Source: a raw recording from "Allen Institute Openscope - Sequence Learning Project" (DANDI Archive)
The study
Head-fixed mice on a running wheel passively watch three 2 s natural movie clips (A, B, C) while two-photon microscopy images four visual cortical areas at two depths each. It asks whether cortical neurons come to predict a learned sequence, and whether this is common to several areas.

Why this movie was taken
It is one of many routine recordings, not chosen for its content. Awake male mouse 703100 (139 days, Cux2-CreERT2;Camk2a-tTA;Ai93 GCaMP6f), posteromedial visual cortex (PM), 172 µm deep, 52 min into a training session with two earlier training sessions on record: random-order block after 500 A-B-C repeats. GCaMP6f in upper-layer excitatory neurons brightens when a cell fires. Left: fluorescence, fixed contrast. Right: dF/F against each pixel's clip median, 0% black to +64% white; flickering speckle is noise. 142 frames, 0 to 59.25 s, about 0.42 s apart, each averaging 4 raw frames; smoothed, motion-corrected by the authors; 1.21 µm per pixel. Stimuli, back to back about every 2 s from -1.3 s: A A B grey C A B C B C C A grey C A C C grey C grey B A C B A C A B B B B (grey is a blank screen). The mouse runs throughout (3 s means 15-43 cm/s).

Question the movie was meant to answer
Which cells, if any, change in fluorescence, when, and is there any relation to the clips, grey screen or running?

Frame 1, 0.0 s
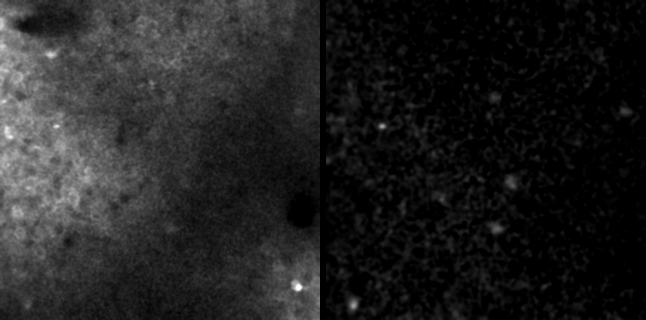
Excitatory neurons of upper layer 2/3 in PM, a higher visual area driven largely by primary visual cortex, are being watched while the mouse sees clips and runs. When a cell fires, calcium enters through voltage-gated channels and binds GCaMP6f. The sensor brightens within tens to hundreds of milliseconds and fades over roughly half a second or more, so each signal is a smeared trace of recent spikes. In other studies, upper-layer cells fire sparsely, and running alters their visual gain. After 500 A-B-C repeats, the random order can test whether cells follow a clip's content, its unexpected position, the grey screen or locomotion.

Many somata appear as rings because the sensor is largely kept out of the nucleus. They are clearest on the brighter side of the field; the dark oval gaps are probably blood vessels. Late in the first A clip, activity is sparse: one cell near the lower corner and a compact spot in the ring-rich tissue, perhaps a small soma or dendrite, stand above their medians, with weaker elevations in a few soma-sized patches elsewhere. The brightest cell, in the opposite lower corner, shows no elevation, so its brightness reflects steady sensor level, not a transient now. One frame cannot link any cell to A or running.

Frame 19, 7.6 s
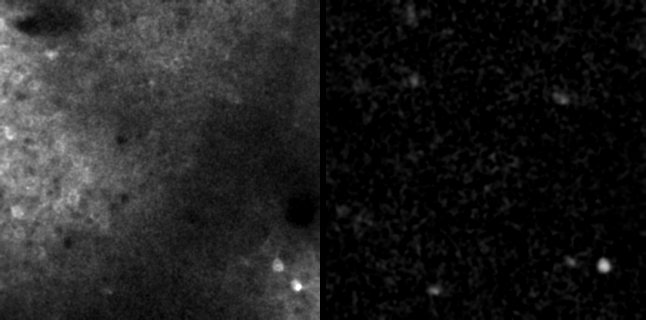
Single PM neurons fire in brief, separate bouts rather than as a population, and two of them already follow A in order. A pear-shaped soma near the field's centre saturates the dF/F range as the first A ends, fades to moderate by 0.6 s into the second, then saturates again 1.8 s into it. Its shape and fine extensions suggest a pyramidal soma with proximal dendrites also loaded with calcium. Between its bursts, an oval soma about 45 µm above it saturates 1.0 s into the second A. Both could follow moments of the clip, though two presentations may coincide by chance.

By about 1 s into B the pear-shaped cell is near baseline, as expected for GCaMP6f once a spike burst stops. A neighbour, roughly 13 µm away, rises from 1.5 s into B, saturates at 1.9 s and is fading 0.3 s into grey, so its firing belongs to late B rather than to grey onset. Now, 0.9 s into C, a different soma beside the steadily bright cell is active, while that bright cell shows no transient. The mouse speeds up from about 15 to 34 cm/s over these seconds, but different cells switch on and off, so running alone does not explain which fires when.

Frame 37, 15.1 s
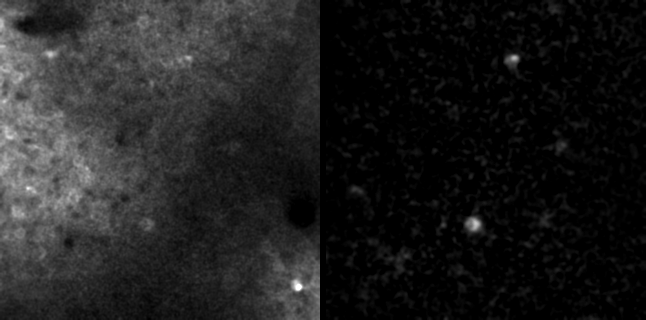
PM keeps cycling through small sets of neurons, and several now return at the same moment of a clip. In this A, which follows C rather than A, the oval soma saturates 1.0 s in and the pear-shaped soma at 1.8 s, repeating their earlier order. A ring-shaped soma near the lower corner and another near the upper edge rise together 1.7 s into one C and again, more strongly, 1.5 s into the next, making them a candidate late-C pair. The soma beside the steadily bright cell, active early in the first C, saturates 0.6 s into the second. The soma that rises 1.4 s into the B between them is a separate neighbour about 15 µm away, weakly active at the same moment of the previous B.

About 1.1 s into C, scattered cells join; one at the field's edge saturates with a fine process, probably a calcium-loaded dendrite, and most fade within 0.8 s. Now, 0.3 s into B, a round lower-central soma that was weaker 0.5 s into the previous B is active with an upper-field soma that flashed early in the first B. Both are candidates for early-B drive. Running means stay at 34-40 cm/s, so large speed swings do not accompany these changes.

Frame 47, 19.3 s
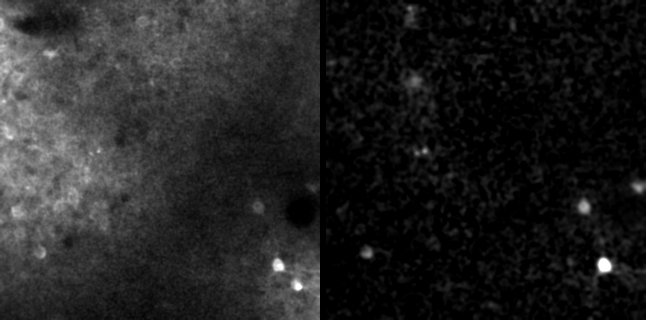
Two successive C clips recruit overlapping but unequal sets of PM neurons. The cell beside the dark oval near the field's edge is moderately active 0.4 s into the first C, strong by 0.8 s, faded by that clip's end, and strong again now, 0.5 s into the second. It was weak or silent in the two earlier Cs, so early-C content drives it unreliably at best. The soma beside the steadily bright cell skips the first C and saturates in the second. It also fired early in both previous Cs, after grey and after B, so the skipped clip looks like variability between presentations rather than a need for repetition.

Mid-to-late B draws few cells; the separate neighbour beside the bright cell is the clearest, rising 1.2 s in, its third B in a row. In contrast, 1.3 s into the first C several scattered cells are active. The lower ring-shaped soma saturates with a fine process, probably a calcium-loaded dendrite, while the upper-edge soma rises with it. The lower soma stays saturated 0.4 s later and is now fading, consistent with a burst that has ended. The pair has fired late in all three Cs seen through, which makes clip content a plausible driver.

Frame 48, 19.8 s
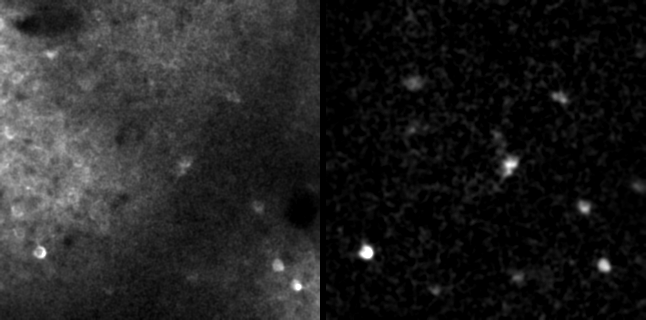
PM's active set turns over within one C clip: about 1 s in, some neurons start firing as others' calcium declines. A lobed soma near the field's centre, absent 0.4 s earlier, is now strongly active with what are probably proximal dendrites. It is probably the cell that saturated 1.3 s into the first C and rose more weakly in the next two, so it is a candidate for mid-C drive. Another soma, in the dimmer tissue above it, rises as it did 0.8 s into the previous C. The ring-shaped soma near the lower corner goes from moderate to saturated, which requires fresh spikes. The soma beside the steadily bright cell drops from saturation and the cell at the field's edge dims, as GCaMP6f does when firing slows; the cell beside the dark oval persists.

Mid-C therefore brings back some of the same cells, although how strongly each fires varies. The lobed soma lies about 55 µm from the pear-shaped late-A cell and is a different neuron, so A and C are read out here by separate cells. Onsets at different moments argue against one synchronous running-driven rise.

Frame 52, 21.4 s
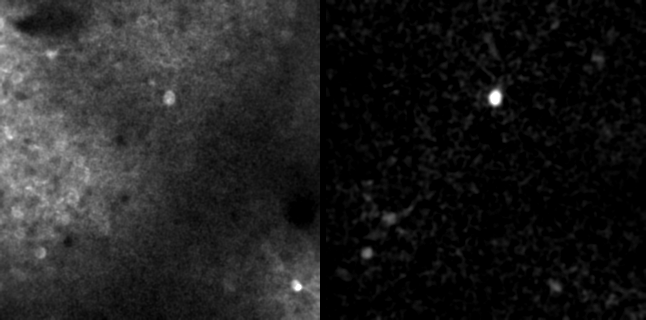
PM's mid-C activity dies away as the clip ends, and the A program restarts about 0.6 s into A. The ring-shaped soma near the lower corner peaks 1.4 s into C, when several fine processes radiate from it. These are probably proximal dendrites carrying calcium from backpropagating spikes, as expected for a strong burst. Its soma stays high until A begins and then fades, about 1.2 s after the peak, plausibly GCaMP6f decay after firing slows or stops. Its upper-edge partner is strong at the same moment and almost gone 0.8 s later, so the late-C pair has now fired together in four Cs. The lobed central soma is also gone by then; a weak spot about 19 µm above it remains, perhaps a neighbouring cell.

Few cells are active 0.2 s into A. By 0.6 s the oval soma above the field's centre has jumped from baseline to saturation, with a faint process, and another cell and its process rise weakly in the ring-rich tissue. The oval cell saturated 1.0 s into both earlier complete As, so mid-A content is a better explanation than spontaneous firing. These staggered changes still show no common running signal.

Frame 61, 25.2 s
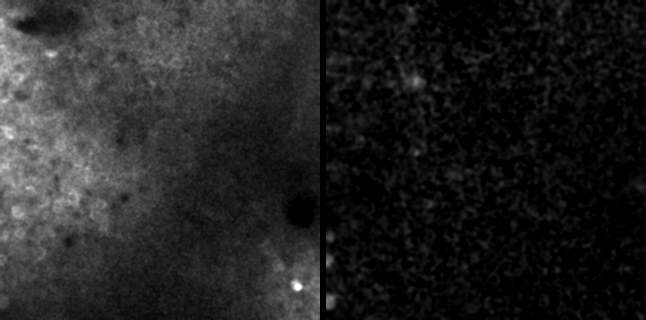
PM's active set enlarges in mid-A, then falls nearly quiet in grey. About 1.1 s into A, the oval cell still saturates, another soma with fine processes saturates near the upper edge, and weaker somata rise across the field. By the A-to-grey switch most are back near baseline, and a triangular soma near the centre, silent 0.8 s earlier, saturates. Its shape, place and timing identify it as the pear-shaped cell, which has now fired late in all four As. That regularity makes clip drive much likelier than coincidence, and the oval cell again preceded it.

During grey, a different upper-edge soma saturates and fades within about 0.9 s, so losing pattern does not silence every cell. The sparse remainder fits reduced visual drive in a running mouse, although 3 s speed averages cannot exclude a change in running.

About 0.4 s into C, the cell beside the dark oval does not rise, weakening its early-C candidacy. A diffuse patch in the upper ring-rich tissue does rise, as it has early in several Cs, and probably reflects weak or out-of-focus cells. Weak patches at the field's edge may come from slight brain movement.

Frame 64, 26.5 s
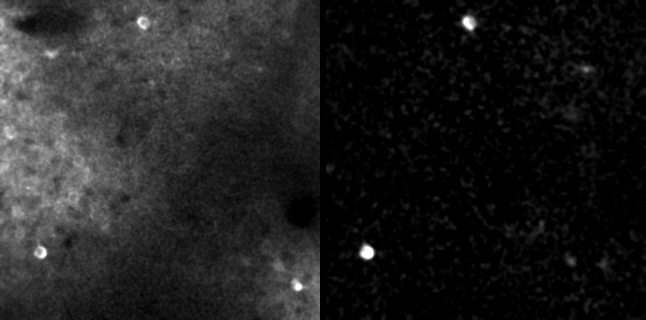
Late C now drives a selective pair of PM neurons, and both have fired late in every C so far. The ring-shaped soma near the lower corner and another near the upper edge are at baseline 0.8 s into C, moderately active by 1.3 s and near or at saturation by 1.7 s, so they probably kept spiking while calcium accumulated. Their sensor-poor nuclei stay dark in the fluorescence. Both are in the same places as in the four earlier Cs, which followed grey, B and C. They have returned here after an intervening A and a grey screen, so late-C content explains them well.

Both start before A, so A cannot have triggered them. The soma beside the steadily bright cell stays almost silent in this C, so its early-C drive is unreliable by comparison. Another soma, above the dark vessel, flashes for only one sample. The rest of the field stays quiet, arguing against a general running-driven rise. The diffuse patch from early C persists 0.4 s before fading; because it has appeared early in earlier Cs, it was probably real weak or out-of-focus activity.

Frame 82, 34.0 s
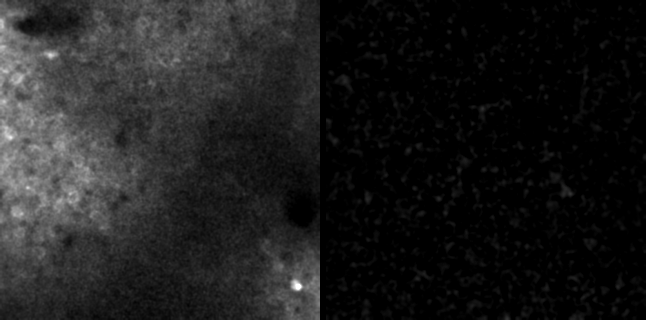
PM's clip-linked firing repeats through A and two Cs, then almost stops in the grey screen. The oval soma above the centre saturates 0.9 s into A and the triangular cell 1.8 s in, the same order as before. The triangular cell is still bright 0.2 s into C, fading from its late-A burst, while another cell fires beside the upper dark vessel. At 0.6 s the cell beside the dark oval near the field's edge saturates, so its early-C drive is unreliable rather than absent.

The late-C pair returns 1.5 s into that C: the upper-edge soma saturates with fine processes, probably dendrites, and the lower ring-shaped soma rises moderately. In the next C, the soma beside the steadily bright cell saturates at 0.7 s, the lobed central soma at 1.1 s and the upper-edge soma again at 1.6 s, with its partner moderate. Clip content plausibly drives all of these, with variable strength.

By 1.2 s into grey, no soma clearly exceeds noise. Because the mouse is still running, lost visual drive explains this better than locomotion does. Isolated spikes may be missed: in this mouse line, fewer than half of single spikes were detected even at high resolution [PMC8060029].

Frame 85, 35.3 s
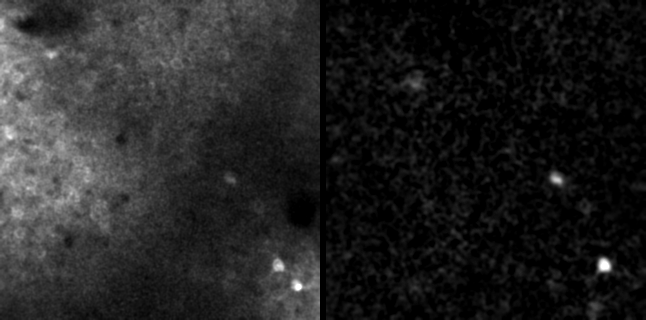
Late grey breaks PM's near-silence, and the C onset then coincides with different firing. About 1.7 s into grey, two spots roughly 18 µm apart, right of the field's centre, rise together from baseline. By 0.1 s into C one saturates while its partner has almost faded, so they are probably neighbouring somata spiking independently, though the weaker spot could be a dendrite. The saturated one is already dimming 0.4 s later, as after a short burst. Both rises begin before C, so C cannot have started them; spontaneous firing or anticipation are possible, and C may have boosted one.

The soma beside the steadily bright cell goes from baseline to saturation by 0.5 s into C. It has now fired early in five of eight Cs, after grey, B and C, and in no A, B or grey, a strong case for early-to-mid-C drive that does not depend on what came before. Its response still varies, with three Cs almost missed, and almost all other cells stay quiet despite running.

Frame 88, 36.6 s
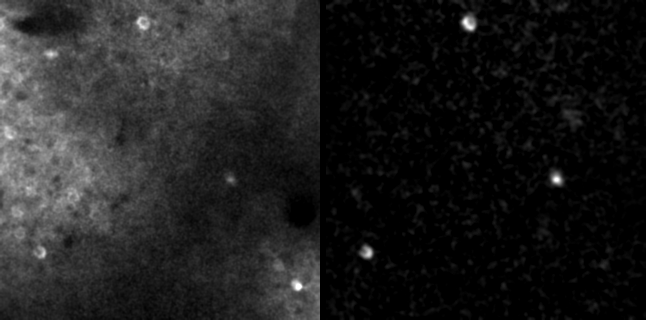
PM's late-C pair fires again, now in a C that follows grey. The lower ring-shaped soma and the one near the upper edge are silent 0.9 s into C, near saturation by 1.3 s, and slightly weaker now, just before grey. Their matching places and joint timing identify them as the cells that fired late in all seven earlier Cs. Because those Cs followed grey, A, B or C, the clip's content explains them better than its sequence position.

Before them, the soma beside the steadily bright cell fades from saturation to almost nothing in 0.8 s. A ring-shaped soma near the field's edge and another above the centre-right cell peak in one sample, 0.9 s into C. The second has risen near this moment in most earlier Cs, so it is a brief but recurring mid-C response. The centre-right cell, dimming after its rise at grey's end, saturates again at 1.3 s. That rebound requires fresh spikes, so its firing comes in at least two bouts, the second possibly C-driven, although it did not fire like this in earlier Cs. These staggered handovers again argue against a shared running signal.

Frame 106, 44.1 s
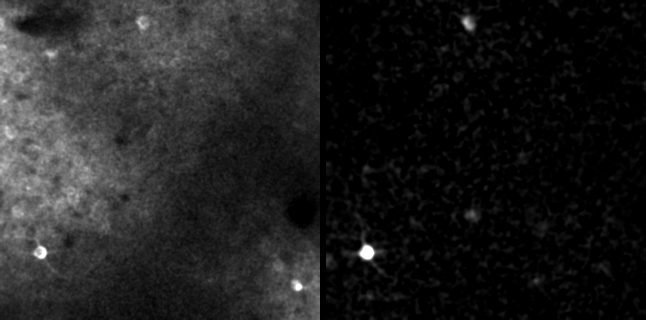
PM now replays its A-linked and late-C cells in the order set by earlier presentations, good evidence that clip content drives them. About 0.8 s into A, the oval soma above the centre saturates again, with fine processes that are probably calcium-loaded dendrites, and the triangular cell follows at 1.6 s. At 0.1 s into C the triangular cell is already declining, so what remains is carried-over late-A calcium rather than a C-onset response. The soma beside the steadily bright cell is active at 0.5 s into C. By 1.3 s the late-C pair is back: the lower soma saturates with several dendrite-like processes, while the upper-edge soma is moderate, so their gains vary separately.

In grey, one soma in the ring-rich tissue saturates or nearly so, and the lower ring-shaped soma rises afresh 0.6 s in, so this late-C cell is not wholly confined to C. An upper-field soma saturates 0.3 s into B with a weaker lower-central cell; both also rose early in the B at 15.1 s. The faint spot late in C lies about 12 µm from that lower-central cell and is probably a neighbour.

Late B is nearly as silent as grey, so near-silence is not by itself a sign of lost visual drive.

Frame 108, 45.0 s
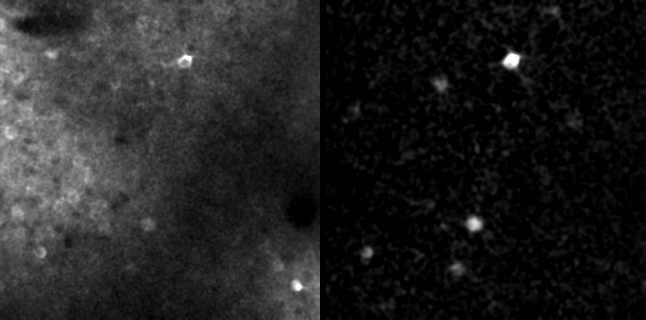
PM hands over from its late-C pair to a different set of neurons just after the C-to-B switch. At 1.7 s into C, the lower ring-shaped soma still saturates but its fine processes have faded. Thin dendrites usually clear calcium faster than somata, having more membrane for their volume, so its firing had probably slowed by then. By 0.2 s into B this soma is weak and its upper-edge partner is gone.

Meanwhile, an upper-field soma jumps from baseline to saturation within one sample, with a faint dendrite-like process. It is in the same place as the cell that fired early in the previous B, and in two others before it, which strengthens its candidacy for early-B drive. Three weaker somata rise with it, consistent with an input volley from B's onset. The lower-central one also rose early in three earlier Bs, so shared chance activity is unlikely for these two. Neither clearly fired early in every B, so their responses vary or depend on what came before.

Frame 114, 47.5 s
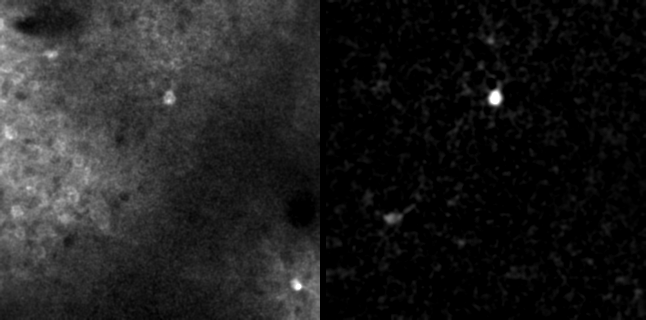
PM fires its A-linked oval soma again, on cue. That cell, above the field's centre, is at baseline 0.3 s into A and saturated now, at 0.7 s. It has saturated 0.6-1.0 s into each of the last six As, after different preceding items, so A's content explains it better than sequence position or running. A cell with a fine process, probably a dendrite, rises weakly with it in the ring-rich tissue, as one did in the A at 21.4 s, hinting at a shared input.

Before this, the early-B group fades over about 0.8 s as calcium clears. A flat spot in the upper ring-rich tissue strengthens meanwhile, then disappears, so decay is not uniform. About 1.4 s into B, a soma beside the steadily bright cell flares strongly and is weak 0.4 s later. It lies about 15 µm from the early-C cell there, which stays silent, and it has risen 1.1-1.5 s into every B so far and in no other clip. Two close neighbours therefore prefer different clips: one early C, the other mid B.

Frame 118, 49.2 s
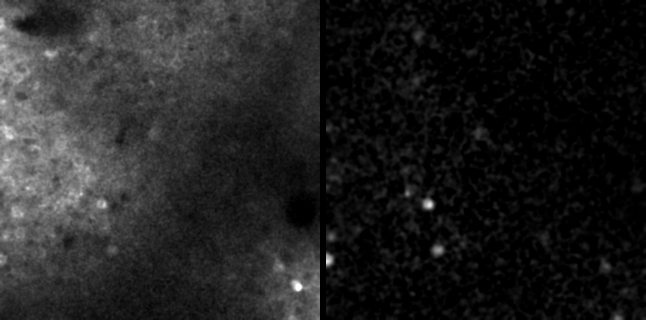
PM runs through an ordered A sequence: the oval soma hands over to the triangular cell about 45 µm below it. The oval cell still saturates 1.1 s into A and is weak 0.4 s later. Its partner is already moderate by then, near saturation at the A-to-C switch and faint 0.4 s into C. The same order has appeared in each A since the one at 0.7 s, and the rise begins before C, so the later glow in C is residual late-A calcium. The staggered timing suggests the two cells follow successive parts of the clip, although local circuit input could contribute.

About 1.5 s into A, a soma near the opposite lower corner from the steadily bright cell saturates, its fifth A in a row, as does one below that bright cell; both then fade, as after short bursts. An edge cell strengthens across the switch, as one did across the previous A-to-C switch, so C did not start its rise. Two somata in or near the ring-rich tissue appear only 0.4 s into C; one has risen early in two earlier Cs, which makes it a candidate for early-C drive. These different onsets again fit separate inputs better than a shared running signal.

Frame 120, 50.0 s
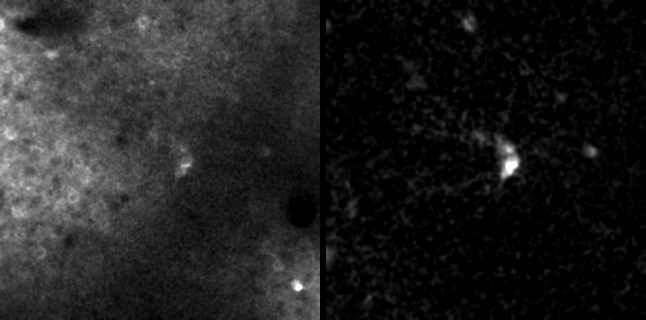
PM changes hands again within this C, and the central lobed soma returns. It is silent 0.8 s into this clip and saturated by 1.2 s, with faint extensions that are probably calcium-loaded dendrites. It has fired 1.0-1.4 s into most Cs, strongly in those at 8.0, 19.8 and 31.9 s, after grey or C, and now after A. Shared mid-C content is therefore a plausible driver, but its strength varies and the two preceding Cs lacked it. The weaker upper lobe could be a thick dendrite, or more probably a second soma, since a spot there glowed alone at 21.0 s.

The early-C candidates in or near the ring-rich tissue have already faded, most within 0.4 s, as after short bursts. Others flare weakly at 0.8 s and decline, including the diffuse patch seen early in most Cs. The upper-edge half of the late-C pair and a soma above the dark oval appear with the lobed cell; the lower partner is still quiet. The soma beside the steadily bright cell barely rises, one of its missed Cs.

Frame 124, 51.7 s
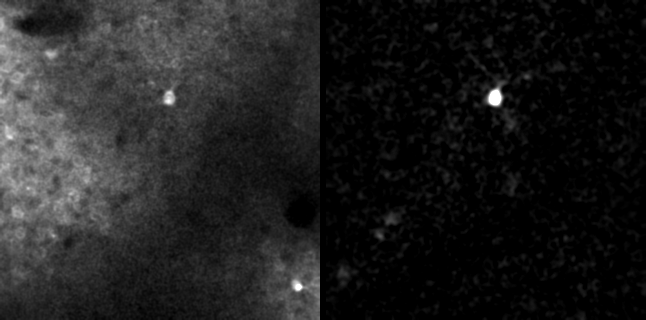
PM finishes C with its late-C pair and restarts its A program. The upper-edge soma, weak 1.2 s into C, saturates at 1.6 s as the lower ring-shaped soma rises moderately from baseline. The pair has now fired late in all ten Cs, so late-C content is the best explanation. Both are near baseline at A's onset, faster than the lower cell's earlier fade, suggesting a shorter burst with few spikes. The central lobed soma dims more gradually over about 1.3 s.

A near-silent field follows, 0.5 s into A. The oval soma then jumps to saturation by 0.9 s, with fine processes that are probably calcium-loaded dendrites. It has now done this in seven As in a row, after A, B or C alike, so its drive looks locked to a moment in the clip rather than to the sequence or the clip's onset. Weak spots rise with it in the ring-rich tissue, perhaps its earlier companion. The mouse runs throughout, so locomotion alone cannot set this timing.

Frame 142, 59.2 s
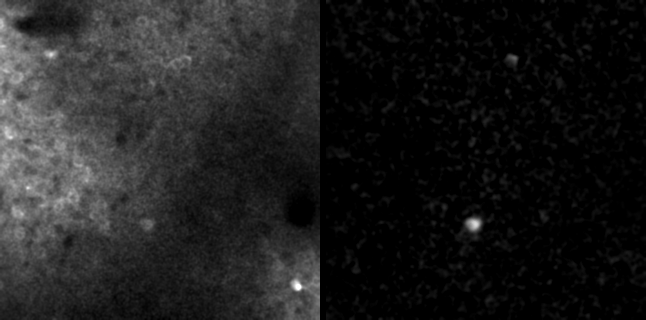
PM completes its A program and meets four successive Bs with a different sparse set of cells. The triangular cell saturates 1.7 s into A and glows moderately 0.1 s into the first B as its calcium clears; neither it nor the oval cell fires again during B.

The soma beside the steadily bright cell that prefers B is strong 1.2-1.5 s into each of the first three Bs, so it has now answered every B seen through. Its early-C neighbour stays silent, so their tuning is separate. An upper-field and a lower-central soma rise 0.2-0.3 s into the second and third Bs and again in the fourth, but not in the first, which alone follows A. The lower-central cell was also weak or silent in the two earlier Bs that followed A. Damping of a B that A predicts is possible, but so are carry-over effects of late A, and three cases are few.

A compact spot near the lower-central soma and an edge soma each flare in only one B, so they could be spontaneous. The lower-central cell and the mid-B cell do not weaken across repeats, so neither shows adaptation. These selective recurrences during running fit clip content better than locomotion.

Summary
PM upper-layer excitatory neurons fire in brief, sparse bouts. Calcium enters with spikes, GCaMP6f brightens, and the signal mostly fades within about a second. Membership turns over within each clip, but many cells keep their place in it. The oval soma above the centre saturates 0.6-1.0 s into all seven As seen through (1.7, 9.7, 21.4, 27.7, 41.6, 47.5 and 51.7 s), and the triangular cell below it follows at 1.6-1.9 s in every A (22.7 and 48.7 s, for example). A lower ring-shaped soma and an upper-edge soma fire together late in all ten Cs (26.5, 36.1, 44.1 s). Two somata beside the steadily bright cell, about 15 µm apart, differ: one fires early in six of ten Cs (19.3, 35.3 s), the other 1.1-1.5 s into all eight complete Bs (46.2, 54.2, 58.0 s). Grey is often near-silent (34.0 s), but so is late B at 40.8 s, and some cells fire in grey.

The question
The movie answers largely. A small minority of neurons change, and many recur at fixed moments of one clip after different preceding items, so clip content explains them better than sequence position. Active patches average about 1.4 per sample in grey against 2.1-3.2 in the clips. No cell shows a repeatable grey response across the four greys; a late-C cell also rose once in grey (37.4 s). Cells switch on and off at different times during continuous running, and the number active does not clearly follow 3 s speed means (r = -0.25, 20 bins), so running shows no obvious control, although such averages cannot exclude gain changes. In other work, faster running often goes with lower activity in PM [PMC8967903]. Sequence prediction is barely tested.

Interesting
1. The oval and triangular cells fire in order within every A. In two recordings of this mouse, six and four days earlier, cells at the same places fire at the same moments of A; the first predates recorded A-B-C training, so the training probably did not create this tuning. Matching the cells across days is probable, not certain. Sparse episodes fixed in movie time, with gains that drift, are known from V1 [PMC8397750]. Scrambling or time-stretching A, or silencing the oval cell, would separate clip drive from local circuit drive.

2. The late-C pair fires together, but its amplitudes do not covary over ten Cs (r about -0.07). They may share visual drive yet have separate gains. Confidence is moderate, because sparse sampling blurs amplitudes and strong peaks partly saturate. Many more Cs, with faster running and pupil records, would test this.

3. The lower-central early-B cell rises 39-52% in six Bs that follow B, C or grey, but only 4-25% in the three that follow A, the trained order. Reduced response to a predicted clip would do this; so would carry-over from late A. This is a guess from few trials found after the fact, and a cell at the same place four days earlier showed no clear difference. Many A-to-B and X-to-B transitions, before and after training, would decide.

4. The steadily bright cell shows no clear transient. It may be overfilled with sensor, unhealthy or simply unresponsive; nuclear filling in high-resolution stacks and targeted recording could distinguish these.

